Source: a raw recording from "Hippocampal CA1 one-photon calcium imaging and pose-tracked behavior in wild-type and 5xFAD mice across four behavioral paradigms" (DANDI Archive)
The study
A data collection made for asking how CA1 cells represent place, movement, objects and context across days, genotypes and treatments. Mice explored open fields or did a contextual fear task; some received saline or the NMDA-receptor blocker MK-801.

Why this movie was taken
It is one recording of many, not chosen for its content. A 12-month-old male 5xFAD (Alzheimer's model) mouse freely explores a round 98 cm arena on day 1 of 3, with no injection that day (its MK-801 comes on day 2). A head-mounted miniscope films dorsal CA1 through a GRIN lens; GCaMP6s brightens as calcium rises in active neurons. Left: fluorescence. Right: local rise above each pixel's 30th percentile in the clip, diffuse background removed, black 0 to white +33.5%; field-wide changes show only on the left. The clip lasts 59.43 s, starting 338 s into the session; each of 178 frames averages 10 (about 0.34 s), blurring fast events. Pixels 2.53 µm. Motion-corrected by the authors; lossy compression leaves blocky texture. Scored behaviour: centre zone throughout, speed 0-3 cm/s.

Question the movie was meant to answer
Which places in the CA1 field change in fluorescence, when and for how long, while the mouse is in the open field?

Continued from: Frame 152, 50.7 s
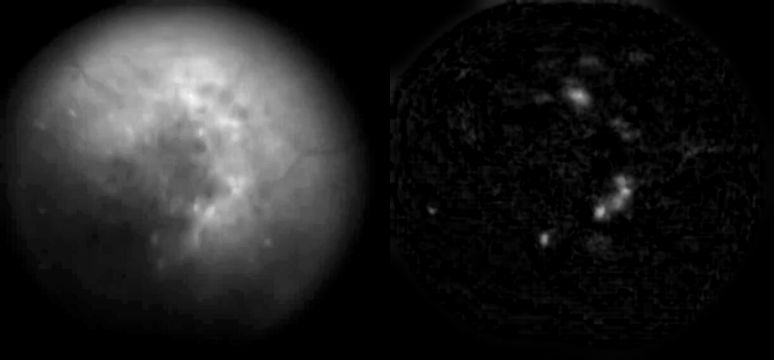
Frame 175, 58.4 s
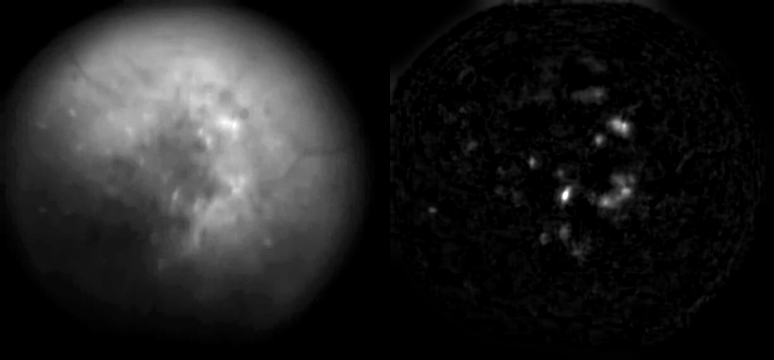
CA1 keeps shifting activity between neighbouring cells and reuses several earlier ones to the end of the clip. The upper-left cell that fired at 38.9 and 41.6 s, left of the cluster, is dark at 52.0 s, strong by 53.4 s, then fades over about 4 s, as expected for a burst followed by calcium clearance. A neighbour just below it, at the site of the brief transient at 1.3 s, is faint at 57.1 s and saturated by 57.4 s. Both are visible together at 57.1 s, so these are two neurons and not one shifting.

Higher up, the source beside the pair's lower cell builds from 52.0 s to about 54 s, probably through repeated spiking. At 54.7 s the pair's lower cell fires abruptly, within one frame of a lobe of the upper group to its upper right, and is already fading by 55.7 s. The second lobe joins by 56.1 s and the two saturate by 56.4 s with clear raw brightening, probably as adjacent cells burst.

The cluster dims to 54.7 s, then brightens again by 56.1 s with a new shape, so its cells are probably re-excited at different times. The down-left cell takes about 10 s to fade from its 47 s burst, with small rebounds near 52 and 55 s that suggest late spikes. Several dim sources appear by 58.4 s, including one beside it; shared input is possible, but the order supports mainly successive recruitment.

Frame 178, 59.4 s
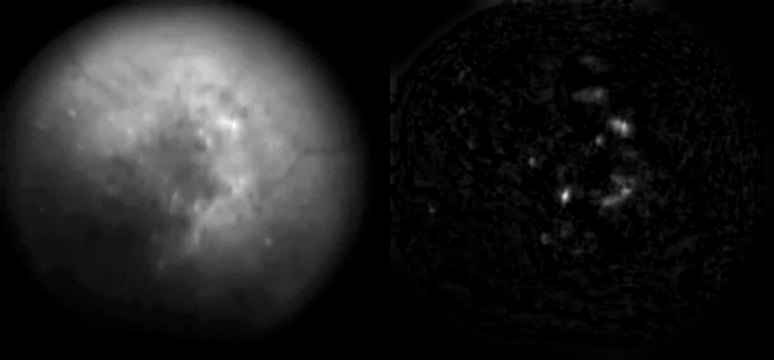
CA1 ends the clip clearing calcium, with no convincing new onset in this last second. The cell left of the cluster shrinks gradually from saturation but remains the brightest source, as expected when a large calcium load is cleared and GCaMP6s unbinds. The cluster and the two-lobed source above it also dim while keeping their shapes, so their strong firing has probably stopped or slowed. The dim sources that appeared at 58.4 s near the down-left cell's site fade much sooner, and most are only traces by 59.1 s, suggesting few spikes or brief neuropil signal. The broad patch near the top barely changes, so it may still receive some drive.

Across this minute, a small set of cells was reused repeatedly, mostly in staggered order with occasional grouped onsets. That fits changing input to readily excited neurons during slow or still behaviour, but this clip alone cannot attribute it to place coding, ripples or amyloid-related hyperactivity.

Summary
CA1 pyramidal cells integrate CA3 and entorhinal input under inhibitory control. When they burst, calcium enters and GCaMP6s brightens, then fades as calcium is cleared and the indicator unbinds. In this slow or still mouse, activity stayed sparse and moved between small sets of cells. A few spots and broad patches were active at 0 s. A central pair joined around 3.7-5.0 s, and the hard-firing cell at 5.7 s. The broadest grouped onset came at 13.1 s, on top of a field-wide brightening that peaked near 15 s, and was followed by staggered recruitment, local firing at 18.5 s and a lull near 21-22 s. From 22.8 s much of the same central set re-engaged. The down-left cell burst at 13.8, 30.9, 39 and 47 s, an upper group at 37.6-37.9 s, and the hard-firing cell's upper-right neighbour at 35.3 and 38.6 s, before that cell itself fired again at 40.3 s. Activity then passed to a cluster on its right (47-48 s) and two cells left of that cluster (53.4 and 57.4 s), before most sources decayed. Mostly staggered onsets suggest successive inputs; occasional grouping suggests shared drive.

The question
Partly answered. The strongest changes were in a central chain running from the pair through the two cells below it (4-17 s, 23-34 s) to a knot of separate neurons around the hard-firing cell: that cell itself (onsets 5.7, 13.1, 24.8 and 40.3 s), a lower-right neighbour (13.1, 24.8 s), an upper-right neighbour about 16 µm away (7.7, 35.3, 38.6 s, weakly 32.6 s) and a right-arm neuron about 40 µm away (18.5, 49.0 s). Others included the upper group (37.6-48 s, again from 54.7 s), the right-hand cluster (47-59 s), the down-left cell and broad top patches. Brief signals lasted 1-2 s; strong ones lasted several seconds, up to about 10 s. The whole raw field also brightened, from about 6% below its usual level at 3 s to 18% above it at 15.4 s. Frames at 12.8, 26.9, 37.9 and 59.4 s show the local sites. Saturation, 0.34 s averaging and overlapping cells limit exact durations, faint sites and cell counts; tissue motion was negligible. Without position data, no link to place is possible.

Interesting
1. A few neurons are reused within a minute: the hard-firing cell and the down-left cell each fire four times, and neighbours within 16-40 µm have their own, different onsets. These cells may be unusually excitable, or their place fields may include the mouse's location. Reuse of the sites is fairly certain; the cause is not. Separating their traces and comparing them with position, other days and wild-type mice would test this.

2. Fading differs between cells. Bursts that saturate neither the raw view nor recur lose half their signal in about 1.7-3 s, whereas the cell that fired at 4.0 s takes nearly 5 s and the down-left cell stays visible for about 10 s after 47 s, with small rebounds. This could be continued spiking or, near amyloid, slow calcium clearance. I favour spiking, with low to moderate confidence. Unsaturated full-rate traces with spike inference, then plaque staining at these sites, could separate them.

3. The field-wide glow broadly follows the mouse's speed: it is highest at 12-18 s, when the mouse moves at 2-3 cm/s, and low when it stands still (rank correlation about 0.56 over 2 s steps, which are not independent). The same mouse on day 3 and two wild-type mice show a similar link (0.68-0.74), so it is not specific to 5xFAD. It could be pooled neuropil and out-of-focus activity, or movement-linked blood flow or light changes. A calcium-independent reference channel would help tell them apart.

